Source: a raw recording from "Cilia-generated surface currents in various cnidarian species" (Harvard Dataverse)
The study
Live cnidarians of many groups (corals, anemones, corallimorpharians, zoanthids, octocorals, hydrozoans, jellyfish and others) were filmed after a concentrated suspension of fluorescent beads was applied, to trace any water movement along the body surface. There are usually three specimens per species, with no recorded treatments or controls.

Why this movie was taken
It is one recording of many, showing colony #2 of Sinularia sp., a soft octocoral (a fleshy colony of eight-tentacled polyps). Beads are 63-75 µm; when they were applied is not recorded. It is magnified colour-camera video under red fluorescence lighting. Beads are bright dots, clumps or clouds, and discs when out of focus; glow enlarges them. Neither cilia nor tissue is recorded as stained. The round black border is the edge of the optics. Scale and orientation are unknown, and the animal may extend beyond the view. The excerpt, chosen for a steady view, has 300 frames 0.1668 s apart (one in 5 kept), 78.0 to 127.9 s of a 197 s video. Beads can also move by sinking, leftover flow or the animal's own movements, and can stick in mucus; whole-view shifts and focus changes may come from the camera or operator.

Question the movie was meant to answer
Do beads move along the colony's surface, and if so, where, in what direction and how fast?

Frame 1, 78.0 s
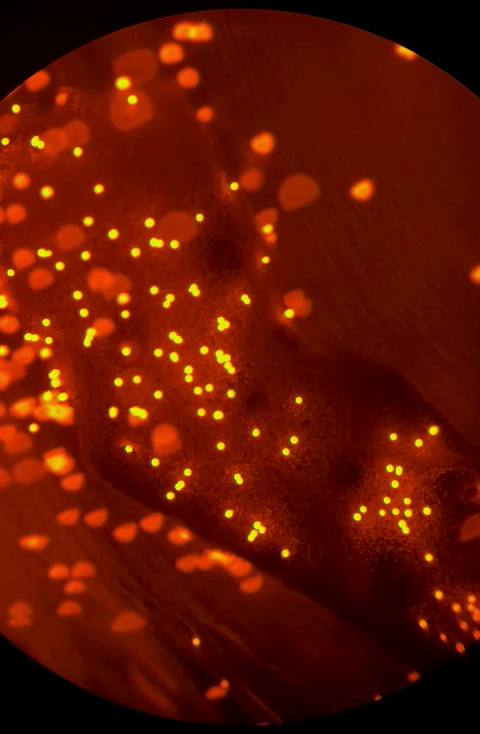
This is part of a Sinularia colony, a soft octocoral in which many small eight-tentacled polyps sit in a shared fleshy tissue, the coenenchyme, stiffened by tiny calcareous sclerites. Gastrovascular canals link the polyps. In octocorals generally, cilia in the siphonoglyph of each pharynx drive water inward, and muscles and hydrostatic pressure extend or retract the polyps. Many cnidarians also have ciliated outer epithelia and secrete mucus, which together can carry particles away. The beads test whether this colony's surface moves water: steady, directed travel along the tissue would suggest ciliary transport, whereas sinking, leftover flow, body movement or mucus trapping could move or hold beads in other ways.

At this moment the colony appears as a broad lobe narrowing toward a second, grainy-surfaced mound, with no clearly expanded tentacle crowns, so its polyps are probably retracted. The grain could come from sclerites, symbiotic algae or both. Many sharp single beads and small clusters lie at the focal depth of the tissue, consistent with beads resting on the surface or its mucus. The larger blurred discs, many beyond the lobe's margin, are beads at other depths. One frame cannot show whether any bead is stuck, settling or being transported.

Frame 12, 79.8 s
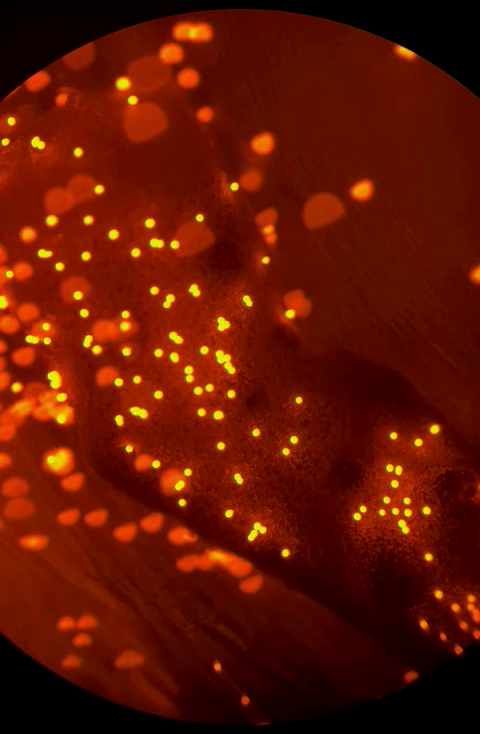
Water next to the colony is moving while most beads on its tissue stay put. Over 1.8 s, nearly all the sharp beads on the coenenchyme and the second mound keep their positions, which supports the earlier reading that they rest on the surface, perhaps held by mucus. Many blurred beads at other depths instead glide steadily over and beside the lobe. Those at the broad flank head toward the margin running to the second mound, while others across the lobe move more obliquely and more slowly. The fastest cover about five apparent bead widths, very roughly 0.2 mm/s. A few sharper beads also travel, some passing stationary neighbours, so the flow reaches close to the tissue in places.

Stationary beads in the same view exclude camera drift, and neither tissue outline nor polyps visibly change, arguing against contraction. Ciliary pumping could contribute, but this broad drift, which extends beyond the lobe, may equally be leftover flow, with sinking adding to it.

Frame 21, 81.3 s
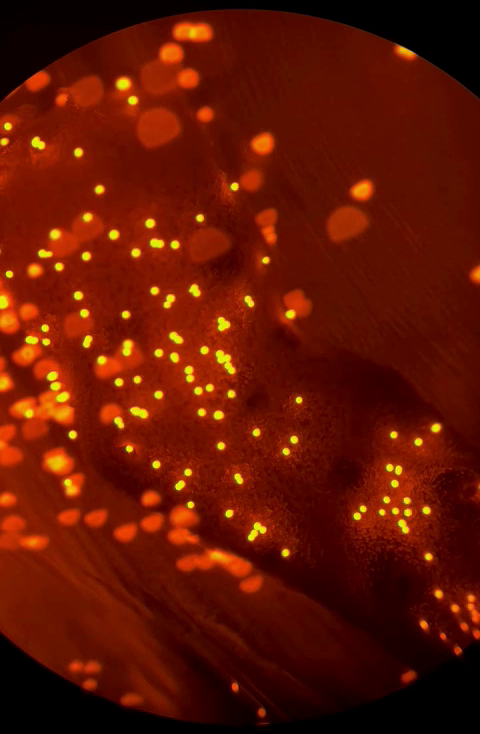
The water keeps flowing past a still colony, and beads close to the tissue seem to move more slowly than those above it. Blurred beads along the broad flank again glide toward the margin leading to the second mound, at about 0.2 mm/s as before. Across the upper lobe, the largest discs still drift obliquely at less than half that speed. A few sharp beads creep one to three apparent diameters past settled neighbours, and one slips across a stationary clump without being caught.

Slower movement near the tissue fits outside flow shearing over the coenenchyme, with mucus or contact adding drag. Strong ciliary transport would more likely move water fastest just above the epithelium, so this weakly argues against cilia driving most of the drift, though bead heights are not measured. Blur alone does not mean a bead is suspended: a row of blurred beads beside the margin stays put, probably settled on a surface at another depth. No polyp visibly opens or contracts.

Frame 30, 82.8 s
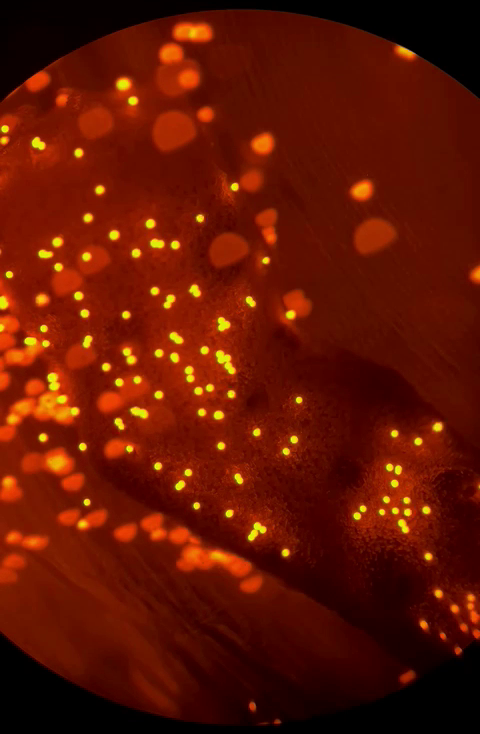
Water above the colony moves in more than one direction while the colony itself stays still. Moderately blurred beads over the broad flank travel about four sharp-bead widths toward the margin in 1.5 s, again near 0.2 mm/s. The largest discs instead cross the upper lobe toward the open water on the far side, at about half that speed. One already beyond the lobe goes nearly as fast as the flank beads. The lobe may be splitting a leftover current, or layers at different heights may be flowing differently.

A sharp bead creeps only about one diameter while a blurred bead beside it covers four, and another slides out from beside a settled bead, so contact or mucus probably slows beads without always holding them. But the most defocused beads, probably farthest from the tissue, are not the fastest, so my earlier shear argument against ciliary driving is weaker than I suggested. The polyps show no visible movement.

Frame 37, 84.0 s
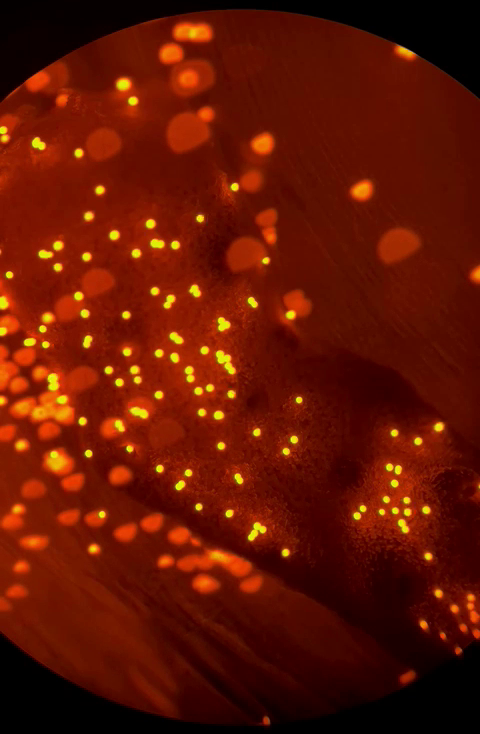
Water keeps crossing the colony's flank and runs out past its margin, while the coenenchyme and its polyps stay still. Several blurred beads that overlapped the settled row along the margin now separate from it and drift outward at nearly 0.2 mm/s, while the row stays put. They were probably passing over the row, although release from it is possible. The largest discs fan out: those over the flank side move mainly toward this margin, and those on the far side toward open water. This fits a current spreading around the lobe, with sinking perhaps contributing.

Two sharp beads over the flank move about two diameters, and one crosses blurred, stationary beads. Since those lie at another depth, the sharp bead is probably suspended, so sharp focus does not prove tissue contact, and the earlier bead "slipping across" a clump may also have passed above it. Most sharp beads over the lobe remain fixed, so coordinated ciliary transport along the tissue is still not evident.

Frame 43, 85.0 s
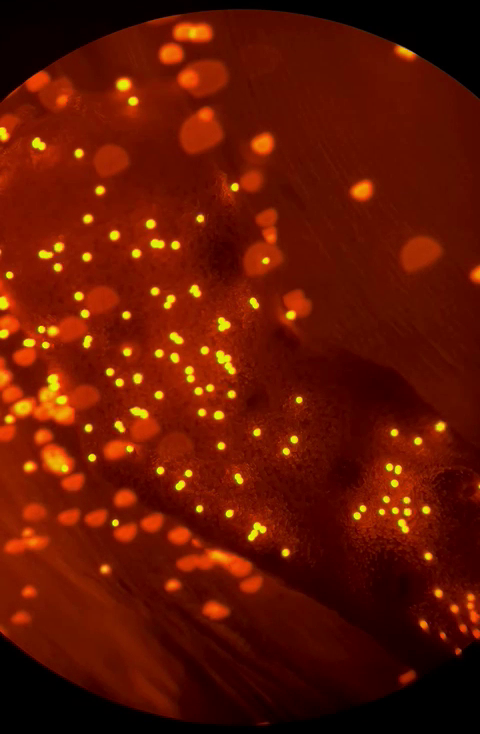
The colony sits in moving water, and nothing it visibly does accounts for the flow. Most beads on the coenenchyme keep their places among neighbours, no polyp opens or contracts, and since 78.0 s the upper lobe and second mound have drawn together at only about 3 µm/s, far too slowly to drive the water. Beyond the flank margin, several blurred beads drift outward about three apparent diameters in 1.0 s, still near 0.2 mm/s. One sharp bead that overlapped the settled row crosses clear of it at roughly half to two-thirds that speed, at a more slanting angle, which adds to the evidence that it is suspended.

On the flank side of the lobe, a few sharp beads creep by a diameter or less, and one closes up on a stationary neighbour until the two overlap. It may be touching mucus or tissue, or passing just above. Such slow, scattered movement close to settled beads fits current slowed by drag near the epithelium. Weak ciliary transport remains possible there, but neighbouring beads do not move together as a ciliary tract would probably make them do.

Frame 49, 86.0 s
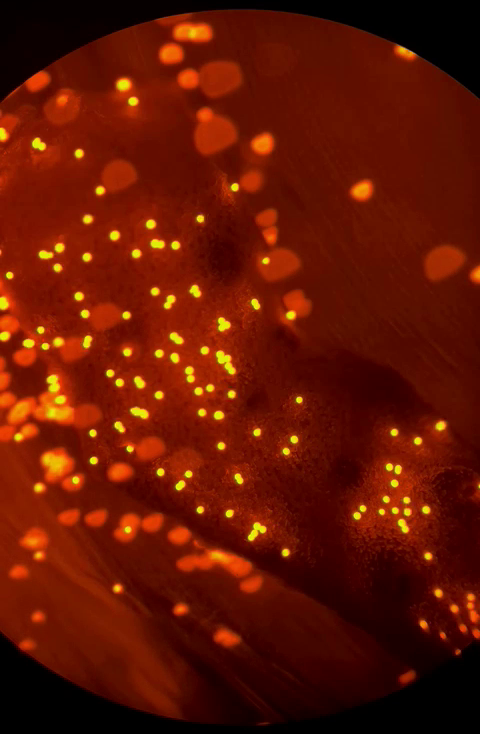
Water still sweeps past a colony showing no polyp activity, and the beads drifting over its margin appear to be passing it rather than being released from it. A blurred bead that began on the lobe side of the settled row glides onto one of the row's beads at about 0.2 mm/s, while the row stays put. A sharp bead crosses the same spot at a steady rate, roughly two-thirds as fast, with no slowing or capture. This supports the reading at 84.0 s that beads leaving the row had been travelling past it.

Over the lobe, the largest discs move at about two-thirds of the flank speed and still fan out; one over open water keeps pace with the flank beads. Near the flank, two sharp beads creep less than one diameter, broadly with the passing water, while most neighbours stay fixed. Drag near tissue or mucus explains this simply, though weak ciliary transport is not excluded. No polyp visibly moves.

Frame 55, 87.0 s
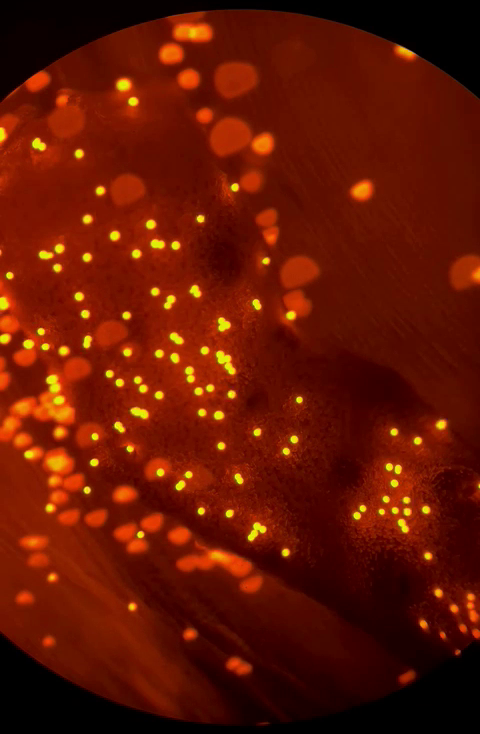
Outside water still slows near the colony, and the tissue itself does nothing visible to drive it. Three beads in fairly similar focus now allow a better comparison than blur did: one well beyond the flank margin travels more than two apparent diameters in 1.0 s, one crossing the settled row about one and a half, and those creeping over the lobe one or less, while most stay fixed. This again favours drag near the tissue over strong ciliary propulsion, although similar focus gives only a rough match in depth and weak ciliary transport could be masked.

Blurred beads now separate from the bright clump at the flank edge and drift outward, while much of the clump stays. They move steadily, as passing beads would, but loose beads leaving mucus could look alike. Over the upper lobe, the largest discs keep fanning out at about two-thirds of the flank speed, consistent with a broad current dividing around it. No polyp visibly opens or contracts.

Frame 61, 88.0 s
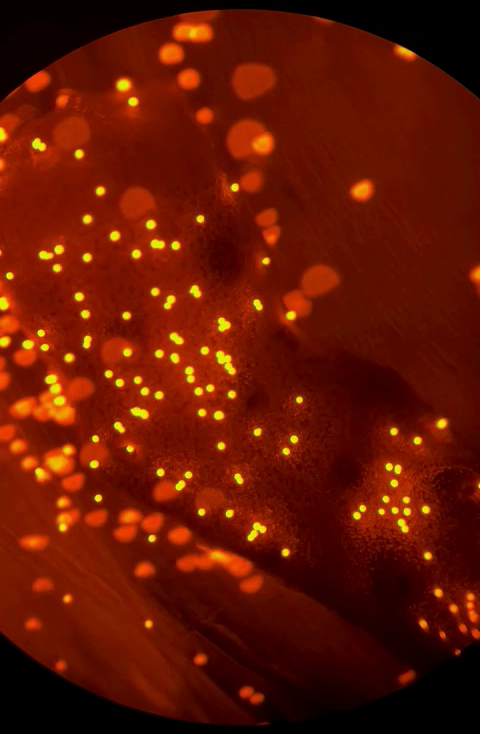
Water at different depths is crossing the flank in different directions, while no polyp is active beneath it. Two sharp beads near the margin move only about one and a half diameters in 1.0 s (about 0.1 mm/s), running roughly parallel to the margin toward the second mound. Blurred beads nearby move two and a half to three diameters, mostly outward across it; one arrives between beads of the settled row, which do not shift. A sharp bead beyond the margin takes an intermediate direction at near-blurred-bead speed.

The slower sharp beads may be nearer the tissue, where drag and the lobe's shape could steer the current. This shared path along the margin also leaves more room for ciliary transport than I allowed at 85.0 s, though two beads cannot establish a tract. On the coenenchyme, a large disc slides completely off a sharp bead that stays fixed, showing that flow above does not dislodge it; mucus or simple resting contact could hold it. No polyp visibly moves.

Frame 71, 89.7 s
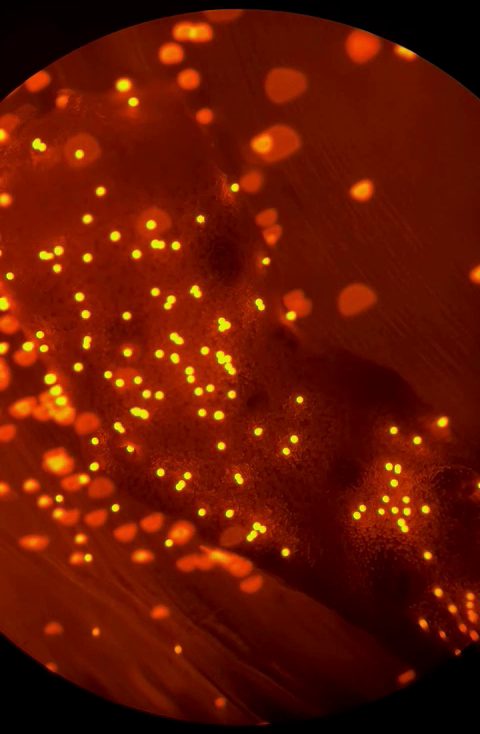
Flow along the colony's flank still grades from slow to fast away from the tissue, as expected for water sliding past a passive body. The two sharp beads noted near the margin keep heading toward the second mound at a steady 0.1 mm/s. A similarly sharp bead starting among the settled row's beads moves obliquely outward at about twice that speed, as do two beads farther out.

The near pair's continued shared course shows that the slow stream along the margin is persistent. Steering and drag by the lobe probably explain it, since a ciliary surface current would tend to be fastest close to the epithelium. Cilia could still contribute, because true bead heights are unknown.

On the coenenchyme, one sharp bead creeps over one diameter among fixed neighbours. A large disc crosses the lower lobe at about 0.2 mm/s without shifting the beads it passes, while discs over the upper lobe go nearer 0.12 mm/s. No polyp visibly opens or contracts.

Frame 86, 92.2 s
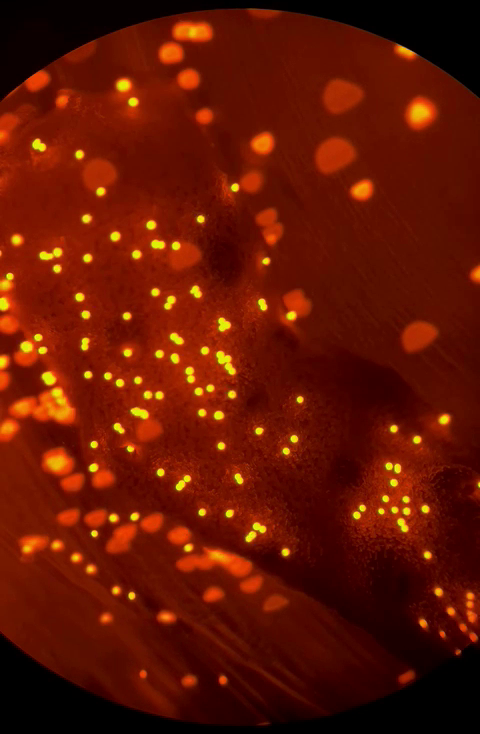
Water beyond the colony's flank is moving in a broad, organised stream, while the colony beneath it shows no polyp activity. Five small beads outside the margin travel together in a loose file at about 0.2 mm/s, roughly keeping their order; the sharpest runs more nearly along the margin than the rest. This coordination lies off the tissue, as expected for bulk flow rather than a ciliary tract on the epithelium.

The two sharp beads near the margin continue toward the second mound but now cover only about one diameter per second, near 0.07 mm/s. They may be settling into slower water near the tissue or touching mucus, or the current there may be weakening.

Past the far side of the lobe, one bead travels at roughly 0.3 mm/s while sharpening, although stationary beads nearby do not. It is therefore changing depth, probably sinking, so vertical motion accompanies the sideways drift. Most beads on the coenenchyme stay fixed, and no polyp visibly opens or contracts.

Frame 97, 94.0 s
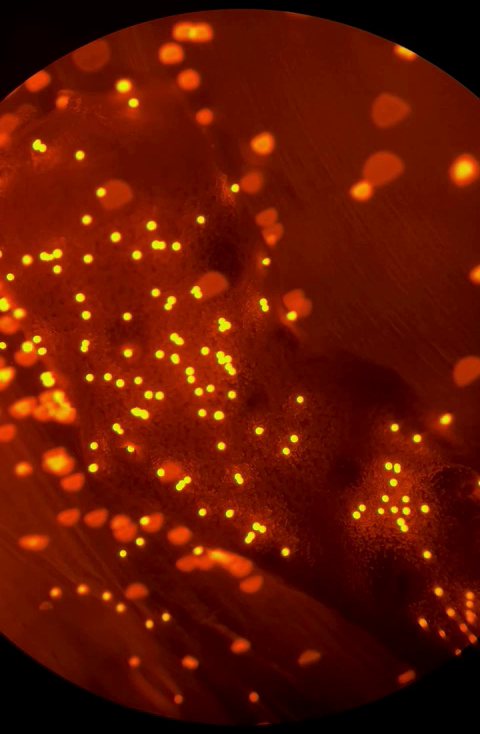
The margin's slow stream now looks like a local effect of the colony's surface, not a fading current. The two slow beads there advance only about one diameter in 1.8 s (near 0.05 mm/s), while two other sharp beads nearby cover about four, near 0.15 mm/s. The file farther out keeps its order at close to 0.2 mm/s. This argues against the general weakening I suggested at 92.2 s. The slow pair have probably sunk into sheltered water or are dragging on mucus, since strong ciliary transport would not be expected to leave them behind.

The current also diverges around the lobe: the file's trailing beads head outward, while its leader turns along the margin. Large discs move at about 0.1 mm/s over the upper lobe and 0.2 mm/s past its far side. The bead described earlier as probably sinking still goes near 0.3 mm/s on a steeper path than neighbouring discs, so it may be in a different layer. Most beads on the coenenchyme stay fixed, and no polyp visibly moves.

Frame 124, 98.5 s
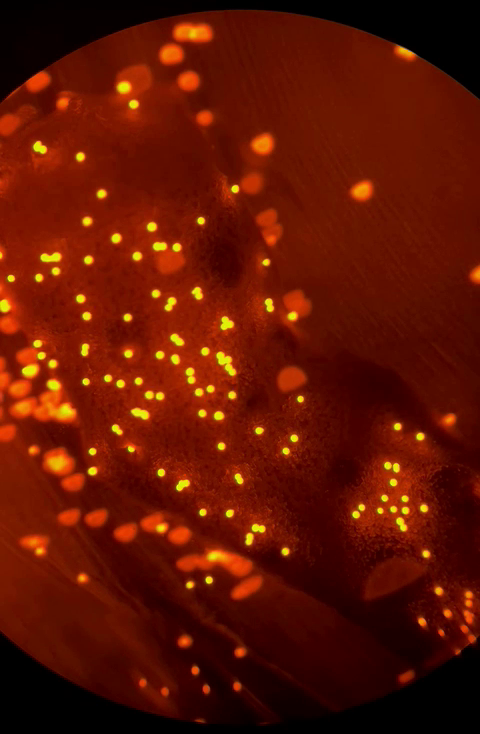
The water speeds up as it spreads off the lobe, while the colony beneath slowly draws together without any visible polyp opening. The upper lobe and second mound, judged by settled beads and tissue texture together, close by about a quarter of a bead diameter in 4.5 s, only 3–4 µm/s. One large disc over the upper lobe meanwhile accelerates from about 0.11 to 0.16 mm/s, and another, heading for the gap between lobe and second mound, from about 0.17 to 0.23 mm/s. This fits a current diverging around the lobe, though beads sinking into a different layer could also change speed.

Along the flank, the slow pair creeps on at only about 0.03 mm/s, one onto a settled bead and the other into the bright clump. Two sharp beads just outside pass the clump at 0.12 mm/s, and the outer file leaves the view at 0.2 mm/s. That gradient again favours drag from tissue or mucus over strong surface ciliary transport.

A huge, strongly defocused shape, probably a bead far from the focal depth, enters near the second mound and travels inward, opposite to the flank stream, at roughly 0.3 mm/s. Recirculation within the container is a likely cause.

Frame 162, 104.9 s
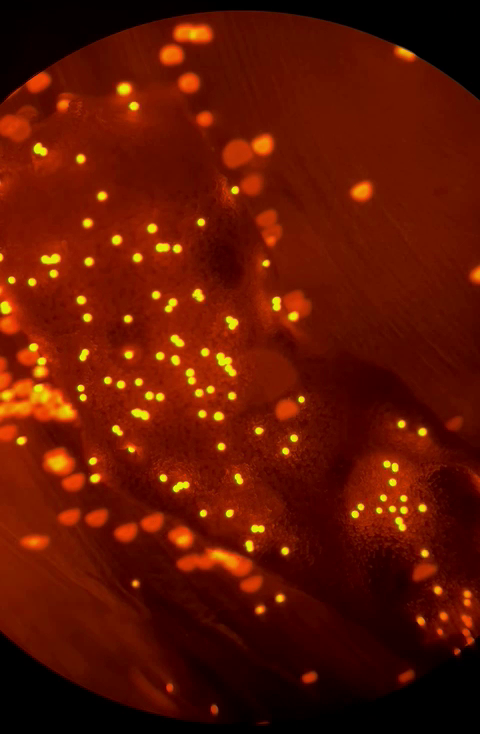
Two layers of water are now moving in opposite directions over the colony, which supports the recirculation I suggested at 98.5 s. The huge blurred shape crosses the gap onto the lobe at about 0.26 mm/s, and two more follow a similar inward path. A less blurred disc passes the first one going the other way at nearly the same speed, then crosses the second mound without shifting the beads there. Such opposed layers point to container-scale flow more than to ciliary transport, although which layer is higher is unknown.

Near the flank, the two sharp beads outside the clump slow from roughly 0.10 to 0.07 mm/s, while a blurred bead leaving the settled row moves at about 0.25 mm/s. The pair may be settling into slower water. The bright clump at the flank edge gains beads, so this sheltered side is collecting them.

Most beads on the coenenchyme ride the tissue, which keeps shortening: upper lobe and second mound close by another quarter of a bead diameter, about 3 µm/s. At the lobe's far margin, a touching pair shifts almost one diameter outward together, and two beads on the upper mound move less. They travel past neighbours that stay with the tissue, so creeping mucus or rolling fits better than tissue deformation. No polyp clearly opens or contracts.

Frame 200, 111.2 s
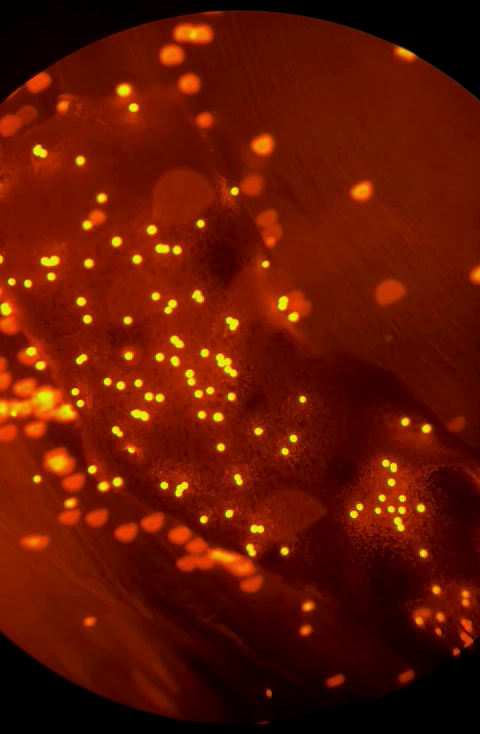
Water keeps recirculating above a colony whose polyps stay quiet, with opposing streams now sustained for several seconds. The first huge blurred shape travels up the lobe at about 0.22 mm/s, and another enters beyond the flank and follows at about 0.27 mm/s. Their outlines rounding toward mid-view fits out-of-focus beads clipped by the optics, not moving tissue. A less blurred disc goes the opposite way at about 0.27 mm/s, skirting the second mound without displacing its settled beads.

Outside the flank, the slowing pair supports settling: the inner bead drops from about 0.045 to 0.02 mm/s, while the outer stays near 0.05. A blurred bead farther out almost stops, probably having reached a surface.

The coenenchyme goes on drawing together at about 2 µm/s between upper lobe and second mound, and most central beads move only with it. Some beads near both lobe margins instead creep outward by roughly half a diameter, below 0.01 mm/s, past neighbours that do not. Shortening tissue would not carry them outward along with it, so sliding mucus or rolling downslope is likelier than swelling. Weak ciliary transport remains possible, but no polyp visibly opens or contracts.

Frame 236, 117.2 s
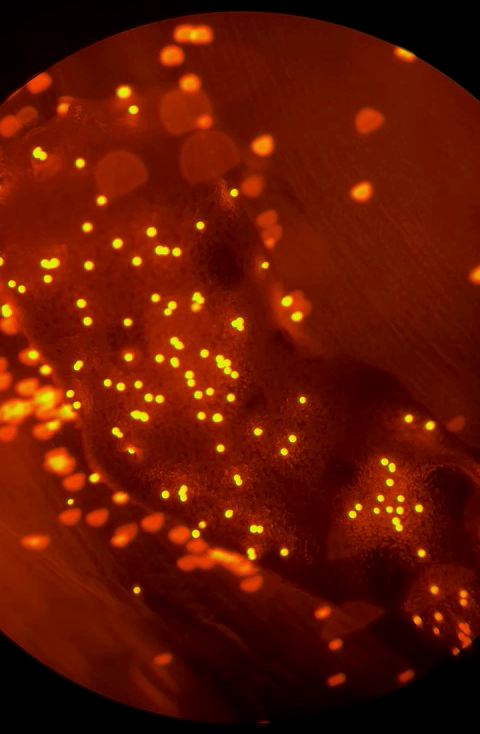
The opposing stream above the colony is slowing and turning, which strengthens the recirculation reading. The leading huge bead slows from about 0.18 to 0.06 mm/s over the upper lobe as its path curves toward the far side. Two others follow more slowly than before, while a less blurred bead beyond that side travels the opposite way, speeding up to nearly 0.3 mm/s. The tissue does nothing visible to reverse the flow.

Over the lobe, a blurred bead sharpens while drifting at a steady 0.18 mm/s, so it is probably sinking toward the epithelium but not yet slowed by it. Along the flank margin, neighbouring sharp beads differ widely: one runs toward the second mound at about 0.1 mm/s, while others barely creep.

Beads near both lobe margins keep creeping outward, at about 0.005–0.01 mm/s, while most central beads stay with the tissue. That tissue is still shortening, upper lobe and second mound closing by about another quarter of a bead diameter, so swelling cannot explain the outward creep. Sliding mucus, rolling or weak ciliary transport could. No polyp visibly opens.

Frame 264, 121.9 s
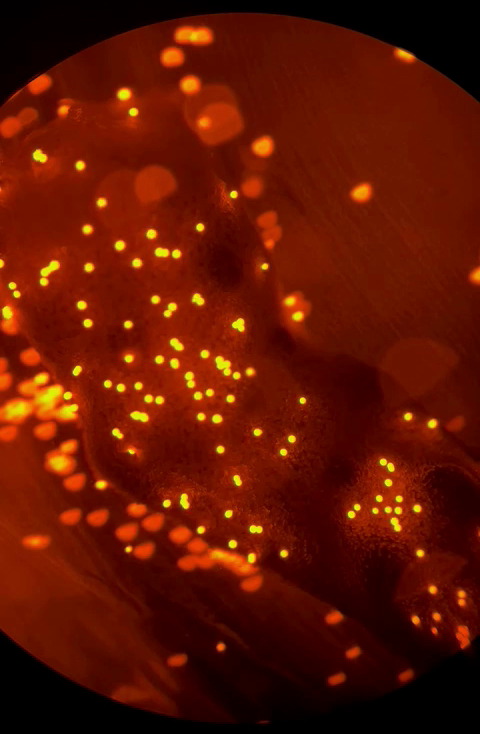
The opposing stream now completes its turn above a colony with no polyp activity, strengthening the case for recirculation. The leading huge bead curves toward the far side and starts back, rising from about 0.06 to 0.09 mm/s. Another over the upper lobe turns likewise, while fresh ones cross inward from beside the second mound.

The bead I thought was sinking over the lobe supports that reading: now sharp, it slows from about 0.18 to 0.14 mm/s among settled beads, probably entering slower water near the epithelium. Along the margin, another sharp bead slows from about 0.09 to 0.05 mm/s as it passes a fixed neighbour, while one farther out holds near 0.18 mm/s. This still favours drag over strong ciliary propulsion.

Near the flank, a touching chain stays level until about 121.5 s, then swings within roughly 0.3 s, its outer end dipping while its inner end and most neighbours hold. Mucus probably links the chain. So abrupt a swing suggests a bead suddenly rolling, mucus giving way or a small local tissue twitch, rather than a steady ciliary current. Nearby beads creep outward at about 0.01 mm/s. Upper lobe and second mound keep drawing together, though beads off the tissue now converge slightly too, so part of this is a change of view. No polyp visibly opens or contracts.

